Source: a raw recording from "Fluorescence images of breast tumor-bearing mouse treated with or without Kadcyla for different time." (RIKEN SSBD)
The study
Nude mice bearing xenografts of HER2-positive human KPL-4 breast cancer cells received indocyanine green-labelled Herceptin (anti-HER2 antibody) intravenously to label the tumour. One mouse then received Kadcyla (trastuzumab linked to the tubulin inhibitor emtansine) on day 0; another did not. The tumour site was imaged through the skin.

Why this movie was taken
It is the control without Kadcyla, for comparison with the treated mouse. Left panel: bright field. Right panel: shortwave-infrared fluorescence of ICG-Herceptin (0.2 mg; 785 nm excitation, emission above 1000 nm), injected by tail vein two days before day 0 (timing inferred from the treated mouse). There are four frames, for days 0, 3, 6 and 9; frame order, panel pairing and use of the same mouse throughout are inferred. The animal was repositioned each session and frames are not registered, so shifts in position are not tumour movement. Pixel size is unknown. Display contrast is fixed, but exposure and illumination are unrecorded, some fluorescence pixels saturate, and signal also depends on how much probe remains, so brightness may not be comparable between days.

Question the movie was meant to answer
Without Kadcyla, do the appearance of the tumour site and the extent and pattern of its antibody fluorescence change over nine days, and if so how?

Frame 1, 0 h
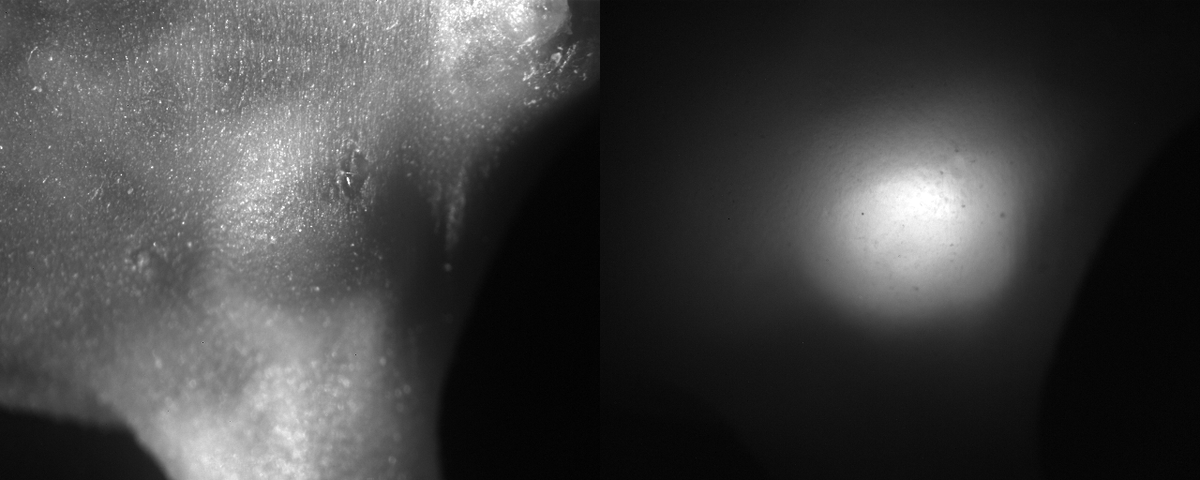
A human KPL-4 breast tumour is growing under the skin of a nude mouse, whose lack of T cells lets the graft survive. HER2, a growth-promoting receptor tyrosine kinase, is abundant on these cells. Injected antibody leaks from tumour vessels, binds HER2 and is partly internalised, then recycled or degraded in lysosomes, while unbound antibody slowly leaves the blood. ICG-Herceptin therefore reports where labelled antibody has been delivered and retained, not directly how many cells are alive. Without Kadcyla no emtansine reaches microtubules, so this mouse tests what the tumour and its label do over nine days. The label is itself an anti-HER2 antibody, so the control is not strictly drug-free.

At day 0, about two days after injection, the tumour has already concentrated the probe: one compact, rounded focus stands far above the surrounding body, which has largely lost or never retained it. The focus underlies a gently raised patch of skin with a small dark, scab-like spot, probably a superficial lesion or nipple, and its brightest part lies just beside that spot. No dark core suggests a large unlabelled region, though saturation at the very centre could hide one. Light scattering in tissue softens the margin, so the halo need not be invading tumour.

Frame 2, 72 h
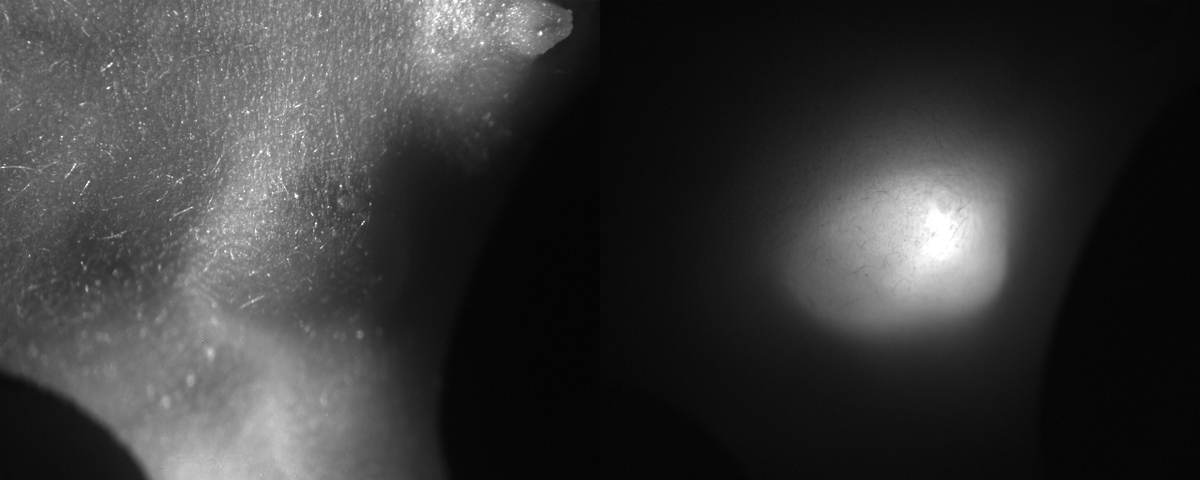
The tumour still holds its labelled antibody five days after injection: its typical brightness has barely changed while the nearby body has dimmed by about a third, so binding and uptake by HER2-bearing cells are probably outlasting clearance from surrounding tissue. The labelled mass has not visibly enlarged. Outlined at the same fraction of its peak, it covers roughly 10 to 15% less area than at day 0, with firmer margins on two sides. A graft lying closer to stretched skin, a different posture or less diffuse signal around it could each tighten the outline, so neither growth nor shrinkage is shown.

Retention looks less evenly graded: a small saturated focus now stands out more sharply within a dimmer but still labelled mass, which tails away on the side opposite the focus. Denser HER2-positive cells, leakier vessels or thinner overlying tissue could each explain it. The dimmer part need not be dying, since dividing cells would also dilute their probe.

The dark crust has gone, leaving a small pale bump that matches a round notch in the fluorescence, which favours a nipple that had been crusted. The fine dark curves are sparse hairs blocking light, not tumour vessels.

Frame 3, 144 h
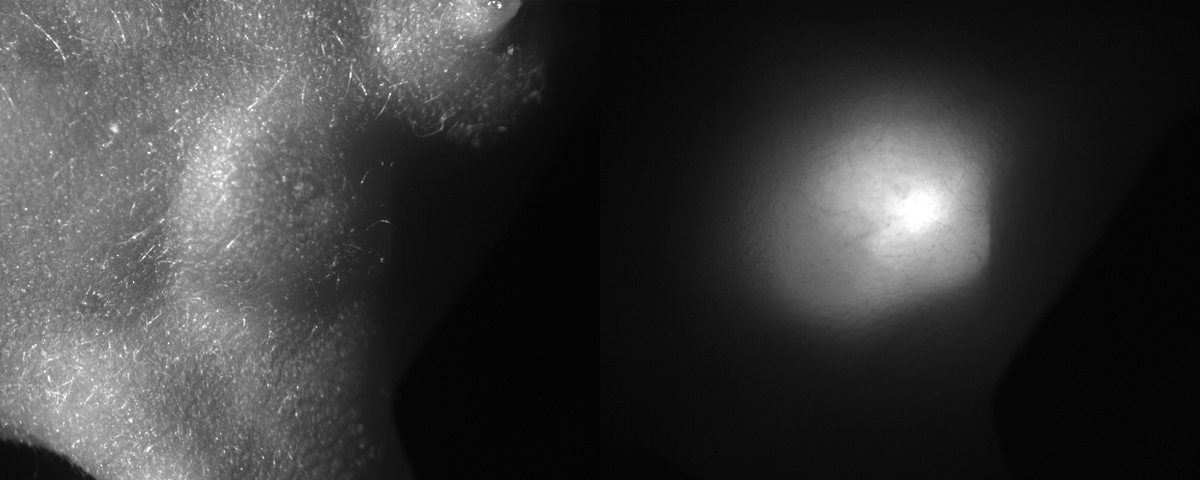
The untreated tumour shows no sign of regressing, but growth is still not established. Its labelled mass is rounder and slightly deeper across its short axis than at day 3, with an outlined area about 10% larger, which only brings it back to roughly its day 0 extent. The skin over it now rises as a clearer dome with a shaded groove at its base. Dividing KPL-4 cells could push the skin outward this way, but a changed posture and a wider scattered halo could produce a difference this small.

About eight days after injection, the tumour still stands far above surrounding tissue, so much of the probe remains, bound to HER2 or trapped inside cells. Some signal could come from dye left after antibody breakdown, so it does not prove intact antibody.

The brightest focus again lies beside the nipple-like bump, despite repositioning. That favours a stable local feature, either a probe-rich tumour region or thinner tissue above it, over a chance effect of posture. No large dark core has opened, so extensive necrosis is not evident, but a deep one could be hidden.

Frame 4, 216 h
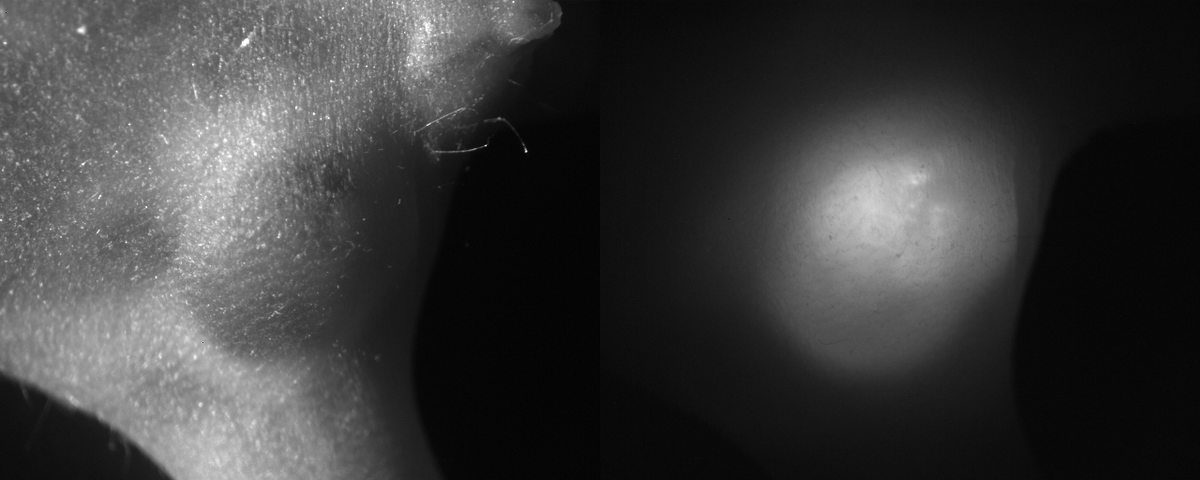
The untreated tumour now shows its clearest enlargement: outlined at the same fraction of its peak, the labelled mass covers about a quarter to a third more area than at day 6, and it remains nearly round. The lowered peak exaggerates this gain, and an outline at fixed brightness grows less, but the skin also forms a larger, steeper dome with a sharper groove along its edge. Continued KPL-4 division is the likeliest cause, although the new posture also reshapes this skin.

About eleven days after injection, the intense focus has faded into a broad, brighter region near a dark skin patch, with a dimmer region farther from it. The peak is lower, yet the summed tumour signal is within about 5% of day 6. If exposure was unchanged, the tumour has kept most of its dye and spread it through a larger mass, as dividing cells would by sharing a fixed amount of antibody among more progeny. In other HER2-positive cells trastuzumab alone is little internalised and mostly recycled (PMC7520337), which would spare much of it from lysosomes. Thicker or poorly perfused tissue could also dim the outer part, so dimming alone does not mean cell death.

Only small bright specks remain near the dark patch, which is perhaps thinned or crusted skin, so the earlier focus did not last. Overall, this control fits growth with probe dilution, not regression; marked loss of probe is not evident.

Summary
Human KPL-4 cells grow under the skin of a mouse without T cells and carry abundant HER2. Known biology is that circulating ICG-Herceptin leaks from tumour vessels, binds HER2 and is partly internalised, while unbound antibody slowly clears. The signal therefore reports delivered and retained dye, not living cells. At day 0 (0 h) the tumour already held a compact, rounded depot far above surrounding tissue, under gently raised skin. By day 3 (72 h) the labelled mass was no larger, but its margins were firmer and a small saturated focus stood out. By day 6 (144 h) it was rounder and back to about its day 0 extent, the skin formed a clearer dome, and the focus persisted. By day 9 (216 h) the mass was about a quarter larger in outlined area, the dome steeper, and the focus had given way to a dimmer, graded signal. The summed tumour signal stayed roughly constant, so continued division with probe dilution, rather than marked loss, probably explains this course. Division itself was not seen directly.

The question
Yes, both change, but the movie answers only partly. The tumour site goes from a gentle swelling at day 0 to a distinct dome at days 6 and 9. The antibody-labelled area stays a single mass: roughly level from day 0 to day 6, then larger at day 9, by about 20 to 30% over day 0 when outlined at a fixed fraction of its peak, though by only a few per cent at a fixed brightness. Its pattern shifts from a broad bright centre (day 0) to a sharper saturated focus within a dimmer mass (days 3 and 6), then to a brighter region near a dark skin patch and a dimmer one farther away (day 9). No frame shows regression, whereas in the Kadcyla-treated mouse the outlined area fell to about a third of its day 0 value by day 9. Growth is likely but not firmly measured, because posture, scattering, saturation and unrecorded exposure affect apparent size and brightness. One mouse and four time points cannot show how typical this is.

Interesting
1. The tumour's brightest point lies beside the dark spot or nipple-like bump on days 0, 3 and 6, sharpening into a focus on days 3 and 6, but only specks remain there on day 9. This could mark HER2-rich cells, leaky vessels or thin overlying skin. I am fairly sure of the pattern, unsure of the cause. Sections stained for HER2, human IgG and CD31, matched to unsaturated images, would separate these.

2. The part of the tumour farther from the dark skin patch is dimmer on day 9, while the summed signal hardly falls. New growth diluting the probe fits best; poor perfusion, necrosis or greater depth could also explain the dim part, and confidence is low. A second anti-HER2 antibody recognising a different epitope, in another dye, injected at day 9, would test present access to HER2; Ki-67, pimonidazole and histology would test growth, hypoxia and death.

3. The tumour appears to enlarge only late, between days 6 and 9, despite carrying Herceptin, itself an anti-HER2 antibody. Naked antibody may be too weak at this single dose, or may only slow growth, as trastuzumab did for JIMT-1 xenografts (PMC3219209); posture could also mask earlier growth. Confidence is low without an unlabelled control. Caliper or ultrasound volumes after ICG-Herceptin, ICG-IgG or saline would test this.

